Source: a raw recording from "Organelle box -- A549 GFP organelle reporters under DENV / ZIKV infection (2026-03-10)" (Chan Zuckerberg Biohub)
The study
Live A549 human lung adenocarcinoma cells, each well carrying one GFP-tagged organelle marker, were imaged every 6 h in two uninfected wells, a Dengue-virus well and a Zika-virus well. It is a general imaging collection; nobody chose this field for what it shows, and it may be uneventful.

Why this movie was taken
It is one of 15 fields of the Zika well (D3) with this marker; uninfected (A3, B3) and Dengue (C3) fields share its layout, scale, frame spacing and fixed contrast. Left, grey: GFP-tagged ACTB, a marker for the actin cytoskeleton; spinning-disk maximum projection, which may not span the cells' whole depth, gamma 0.7, brightest parts can saturate. Right: label-free phase of the same field, one plane, reconstructed from brightfield. 0.353 µm per pixel. Only 4 frames, at 0, 6, 12 and 18 h after the first; filming began a few hours after virus was added (exact delay and dose not given). No channel reports which cells are infected. Cells can move, divide or detach unseen between frames. No correction for bleaching, drift or focus was added. Fields of one well may overlap and are not independent replicates.

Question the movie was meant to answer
Do cell shape, cell number, or the level and distribution of GFP-ACTB change over 18 h in a Zika-exposed well, and how does this compare with the uninfected and Dengue wells?

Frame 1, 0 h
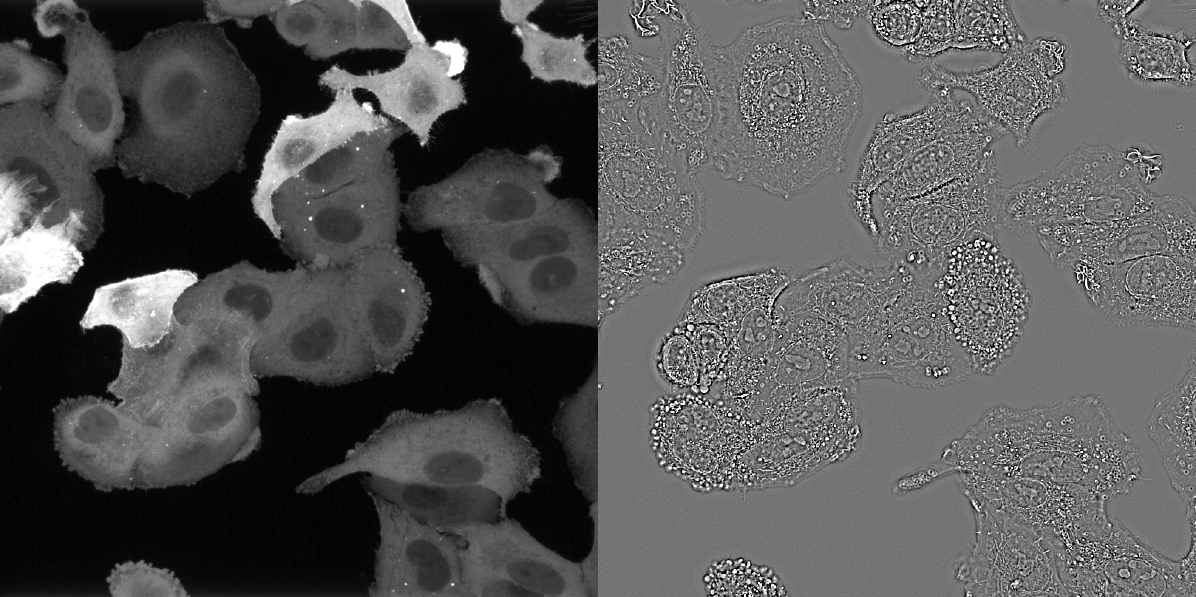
A549 cells are flat, lung-derived epithelial cells that use actin to hold their shape, crawl and divide. Actin monomers assemble into a cortex under the membrane, protrusive networks at free edges and contractile bundles, while a soluble pool supplies new assembly. From other work, Zika virus replicates on remodelled ER membranes and can reorganise actin and microtubules around the nucleus [PMC10766649], and can later cause rounding and death. The test here is whether shape, number or GFP-ACTB changes over 18 h, but nothing marks which cells are infected.

At this point, a few hours after virus addition, most cells are attached and spread in small islands with open substrate between them. GFP-ACTB varies greatly between neighbours, probably through unequal expression. Most cells carry a dim, diffuse cytoplasmic signal that dips over the nucleus, consistent with much soluble actin, though fine filaments could be lost in it. The few bright cells show actin-rich edges, short spikes and, in one, fan-like protrusions lying across a dimmer neighbour.

Several cells are already packed or rimmed with refractile granules in phase, including one at the end of the central island and an isolated one. Along their rims the granules coincide with small round bumps filled with GFP-ACTB, so those are probably surface blebs; granules further in could also be vesicles or lipid droplets. Whether stress, normal variation or early infection causes them cannot be told from this frame.

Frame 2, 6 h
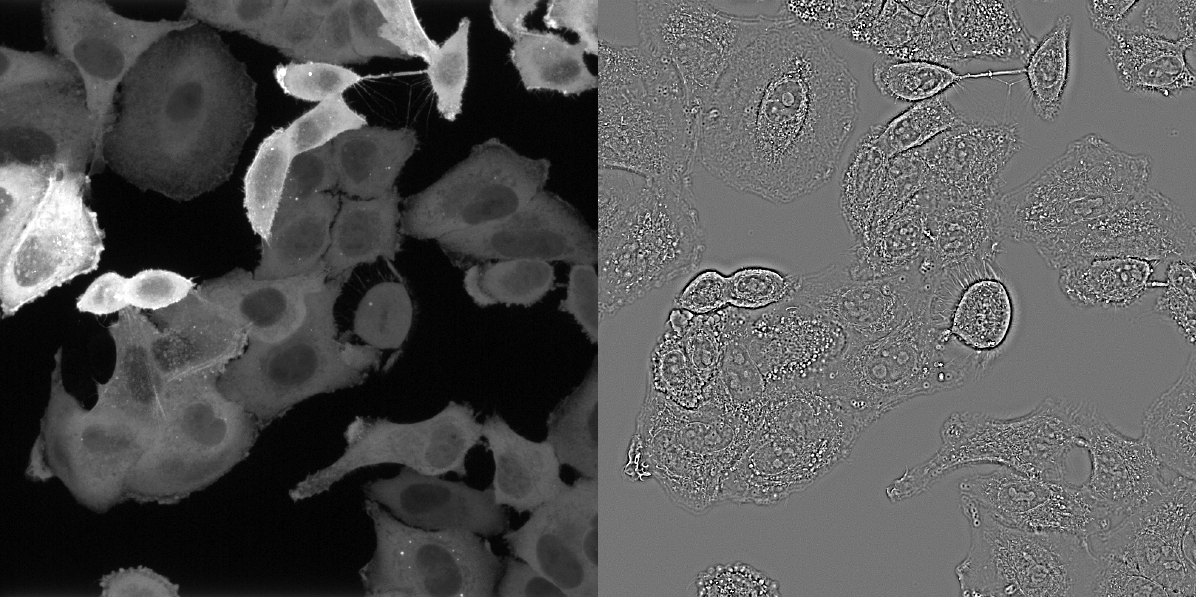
The population is still proliferating, with no clear sign of virus-induced collapse. At the end of the central island, where the granule-packed cell sat, a cell has rounded up for mitosis. Its GFP-ACTB is now even, without a nuclear shadow except for a narrow dark central bar, probably a metaphase plate seen edge-on. Thin retraction fibres still anchor it to the substrate. If it is the same cell, its earlier granules did not mark imminent death.

Elsewhere, divisions probably completed unseen. In the group above the central island, four dim cells occupy the place of two, and the neighbouring bright cells now form similarly bright pairs, as expected if daughters share the parent's GFP-ACTB. One bright pair is joined by a long thin strand, either a late division bridge or a tether left as the cells separated. Right of the island, a spread cell has given way to two compact cells linked by a short straight bridge, so they are probably new sisters. Below them, the long-tailed cell has become two joined cells of similar signal, apparently another division.

The granular cells at the island's lower end look flatter and less rimmed with granules, whereas the isolated one remains granular. Infection status is still unknown.

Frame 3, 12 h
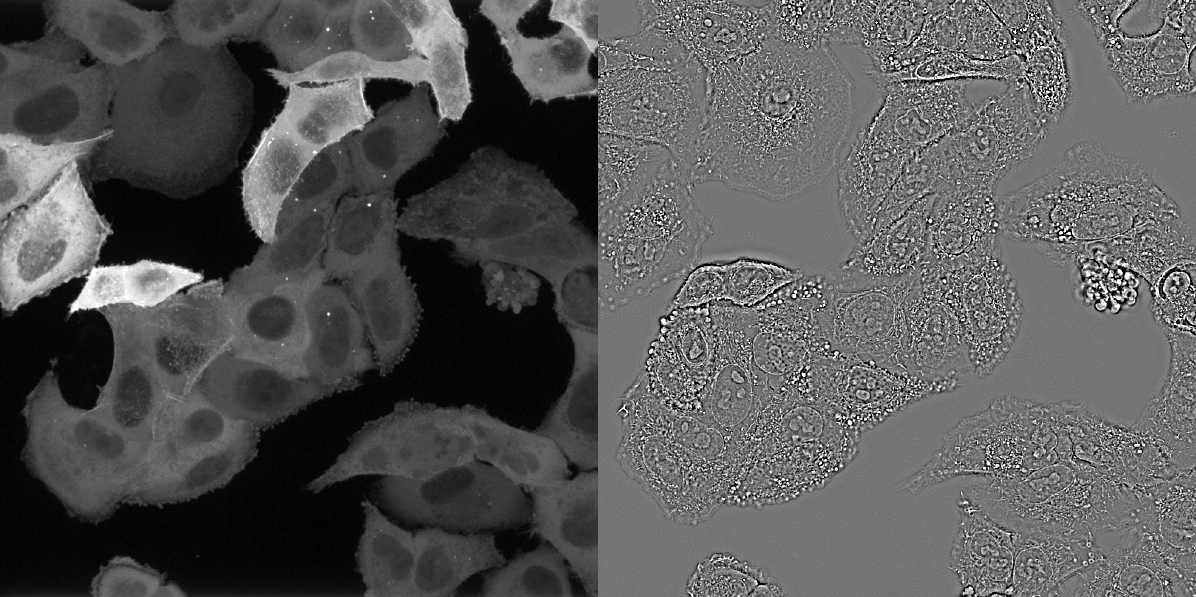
The island keeps growing, while one cell nearby is dying. Where the metaphase-like cell stood, two dim, flattened cells now sit against the island, most likely its daughters. This supports the mitosis reading: division finished and adhesion was re-established within 6 h. The compact brightest pair has also flattened along a shared straight contact, and the long strand between the other bright cells is gone, so it was temporary.

Right of the island, one of the two probable sisters seen at 6 h is now a cluster of blebs. It still holds GFP-ACTB at about the level of the flat cells beside it, with brighter internal spots. This resembles apoptotic breakdown, in which actomyosin contraction blebs the membrane, but Zika, ordinary culture death or a faulty division could each explain it. Its probable sister at the field edge looks compact, with a refractile rim on its nucleus but no blebs. The large flat cell above them is still spread, yet coarse refractile vesicles have gathered around its nucleus, and its GFP-ACTB is mottled and about a third lower than at 0 h. A similar vesicle cluster has appeared in the long-tailed cell. These changes suggest organelle stress, without showing its cause.

Refractile beads line more of the island's free edges, matching small GFP-filled bumps, probably blebs. Fine actin filaments show over some nuclei, probably on the upper cortex. The large bright cells at the left look dimmer, through spreading, dilution or bleaching.

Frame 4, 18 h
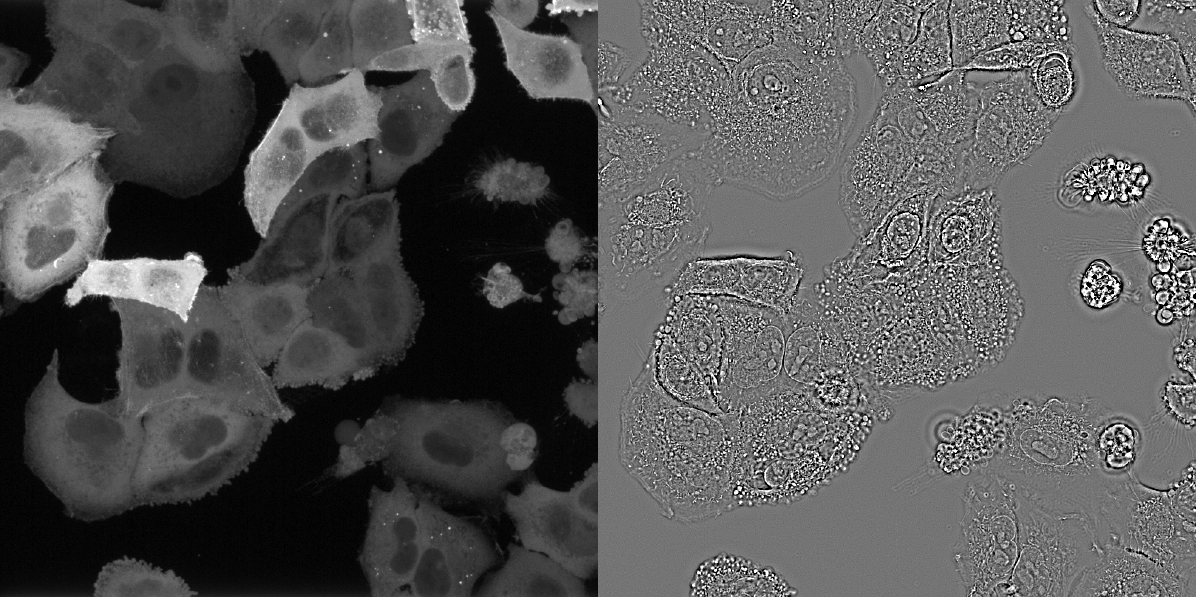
Death now takes in a whole group rather than one cell. Right of the island every spread cell has given way to compact, blebbed bodies, including the flat cell that carried perinuclear vesicles at 12 h and, at the field edge, the blebbed cell's probable sister. Below, both halves of the long-tailed pair have collapsed, one into a blebbing clump and one into a round body. The flat cell between them matches their dimmer underlying neighbour, which has probably spread into the space they left. Retraction fibres radiate from several bodies, showing that they pulled in from a spread shape, probably by actomyosin contraction as in apoptosis. The remnants keep GFP-ACTB; the body first seen at 12 h is about twice as bright, as expected if it condensed.

In the central island, two adjacent dim cells now show a new pattern: GFP-ACTB is pushed out of a broad zone around the nucleus, to less than half the level outside it, while phase shows a sharply rimmed nucleus inside. Swollen or expanded organelles would exclude cytosolic actin like this. In other work Zika drives ER-derived vacuoles around the nucleus before death [PMC6971992], but no ER or viral marker confirms that here.

The island otherwise stays attached with beaded edges, and the brightest pair has new corner knobs. In the bright cell at the left, a granular mass has built up beside the nucleus since 6 h, and the notch it occupies, visible at 12 h, is deeper. A replication compartment or ordinary organelle crowding could do this. Survivors show no general rise in GFP-ACTB.

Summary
A549 cells use one actin system to spread, divide and, when dying, contract. At 0 h most were flat and attached, with a largely diffuse GFP-ACTB signal, consistent with much soluble actin, and actin-rich spikes or protrusions at some free edges. By 6 h one cell had rounded for mitosis, held by retraction fibres, and several others had apparently divided unseen. By 12 h the rounded cell's probable daughters had flattened into the central island, so adhesion recovered within 6 h. The first blebbing body appeared right of that island at 12 h, while two spread cells nearby gathered vesicles around the nucleus. By 18 h those cells and several others had collapsed, some leaving radiating retraction fibres, as expected if actomyosin contraction pulled in spread cells. The central island largely stayed attached, but two of its cells had lost GFP-ACTB from a zone around the nucleus. Beaded edges were not a reliable death signal: the isolated cell was beaded at 0 and 6 h, smoother at 12 h, beaded again at 18 h, and still attached.

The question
Shape changed clearly: mitotic rounding was temporary, whereas collapse took in a local group between 12 and 18 h. Cells were not counted, but GFP-positive cover rose from 59 to 69% of the field by 12 h, then fell to 64%. In one field from each uninfected well, cover rose throughout (35 to 67%, 36 to 57%) and no blebbed dying body was seen. Blebbing deaths also occurred in two other Zika fields, and a few dying cells in one Dengue field. This favours a virus effect, but one or a few fields per well, sparser controls and unmarked infection do not prove it. In other work, low-dose Zika killed A549 cells lacking the RNA sensor RIG-I, with shrinkage and blebbing, but hardly affected normal A549 cells [PMC7349056], so early death here cannot be assumed viral. Median GFP-ACTB fell 17%, much like one uninfected field (15%; it rose in the other), so there is no virus-specific change in level. Distribution changed locally: perinuclear exclusion appeared at 18 h here and in another Zika field, but not in the uninfected or Dengue fields seen.

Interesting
1. Death was clustered and probably followed lineage: both sisters of two pairs that seem to have divided before 6 h collapsed, while the central island largely survived. Shared infection or stress inherited from a parent, local spread, or signals from dying neighbours could explain it. Clustering is clear, kinship probable, cause unknown. Test with faster imaging, Zika envelope staining afterwards and a caspase reporter.
2. The GFP-free zone around two nuclei could be swollen ER, other vacuoles or a viral replication region. The exclusion is clear; a link to Zika is only suggested. Test with the archive's ER-marker wells and double-stranded RNA staining.
3. The dark gap at the island's left edge is occupied: phase shows at least one cell there in all four frames, with almost no GFP-ACTB. It may have lost or silenced the tag, so GFP alone undercounts cells. I am fairly confident, and the Dengue field has similar cells. Notched or lobed nuclei, by contrast, also occur in uninfected cells, so alone they do not indicate infection.

